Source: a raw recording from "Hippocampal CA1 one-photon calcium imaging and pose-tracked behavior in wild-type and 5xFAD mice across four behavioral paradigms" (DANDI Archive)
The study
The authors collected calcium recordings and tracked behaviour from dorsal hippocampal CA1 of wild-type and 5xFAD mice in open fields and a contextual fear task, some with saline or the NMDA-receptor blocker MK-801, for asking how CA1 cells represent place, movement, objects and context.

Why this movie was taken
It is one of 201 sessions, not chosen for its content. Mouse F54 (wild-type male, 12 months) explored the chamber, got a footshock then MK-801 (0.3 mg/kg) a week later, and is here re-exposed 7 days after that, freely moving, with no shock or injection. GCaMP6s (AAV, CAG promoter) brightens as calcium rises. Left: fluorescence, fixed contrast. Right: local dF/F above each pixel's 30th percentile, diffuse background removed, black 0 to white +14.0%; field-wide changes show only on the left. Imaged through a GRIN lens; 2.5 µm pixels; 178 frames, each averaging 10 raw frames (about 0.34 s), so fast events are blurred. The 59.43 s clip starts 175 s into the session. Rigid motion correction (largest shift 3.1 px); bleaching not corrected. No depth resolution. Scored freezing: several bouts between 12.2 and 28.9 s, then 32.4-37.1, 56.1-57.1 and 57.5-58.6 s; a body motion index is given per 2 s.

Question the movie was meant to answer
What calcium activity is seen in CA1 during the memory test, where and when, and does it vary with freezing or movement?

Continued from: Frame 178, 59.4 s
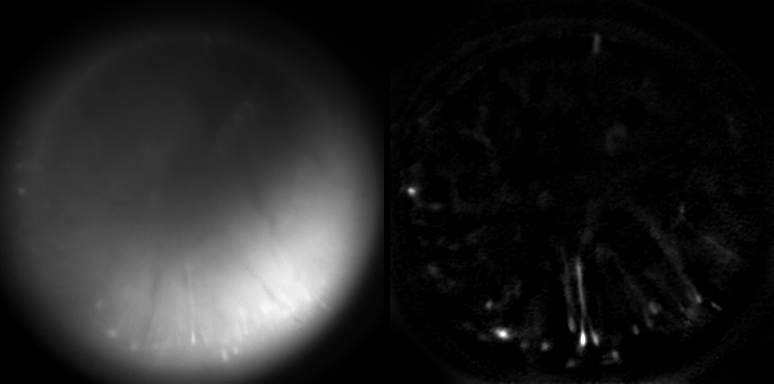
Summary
CA1 pyramidal neurons receive CA3 and entorhinal input on their dendrites, and spike bursts open calcium channels that GCaMP6s reports over a second or more. Somata lie along an arc and apical dendrites point inward, because the layer is tilted or because dendrites running in depth look radial through the lens. Throughout the minute, changing subsets of cells took turns being active, with wide surges at 5.0, 9.7 and 20.5 s. Single cells kept bursting through the freezing bouts of 12-29 s. From 29 s recruitment broadened and diffuse fluorescence rose. In the central field it reached about 15% above baseline by 36 s, although the mouse was freezing (32.4-37.1 s), and stayed there until 51 s. It then fell to near baseline by 54.4 s, before the last two bouts and while the mouse still moved. Resolved cells burst in succession from 38 to 54 s, then became sparser. Dendrites lost calcium signal before somata, and some refilled, probably with fresh bursts.

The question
The movie answers this partly. It shows where and when: sparse, rotating transients in somata and dendrites along the arc, blurred central cells, and a slow diffuse rise (20.5, 36.3, 48.3 s). Freezing did not silence CA1. Between 12 and 29 s the active area of the arc was the same in and out of bouts (about 1.8%), a compact soma fired anew at 35.6-36.3 s within a bout, and another burst began at 58.4 s. The blurred signal did vary with behaviour: diffuse fluorescence rose within a second of the end of all seven bouts in that period, and the central round body usually joined (most clearly 20.5, 26.5 and 29.2 s). That is more than shifting the bouts in time would give. The long bout broke the pattern, with rising activity. Over the whole clip, arc activity and diffuse fluorescence correlated with the motion index (rank correlation about 0.5), but both drift slowly and the link is not secure (about one shift in ten matches it). Similar rises at bout ends appeared in two other mice and not in a further two, one of them a saline control. Nothing here can be attributed to memory or earlier MK-801.

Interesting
1. Dendritic calcium fell faster than somatic calcium. In six isolated events in three places along the arc, the dendrite halved in 0.6-1.1 s and the soma in about 2-3 s or more, each against its own peak, so weak signal alone does not explain it. Slower somatic decay is also reported in cortical pyramidal cells (PMC6974354). Confidence is moderate, since continued spiking or blurred neighbours could prolong the somatic signal. Fit decays at the full frame rate and confirm with two-photon imaging.

2. The central round body and diffuse signal surged as short freezing bouts ended (20.5, 26.5, 29.2 s). Arousal or movement onset may excite a wide, out-of-focus population; in head-fixed mice, some CA1 place cells fire more during arousal changes in immobility (PMC13400744). Confidence is moderate for the timing and low for the cause, because head movement or haemodynamics could contribute. Align many sessions to bout ends, with a calcium-independent channel and pupil or face tracking.

3. A curved process became intense at 43.0-43.6 s without an equally bright soma. It could be a local dendritic spike or plateau, which could drive plasticity. Confidence is low, because the soma may be out of focus. Volumetric imaging of sparsely labelled cells, or dendritic recording, would test this.

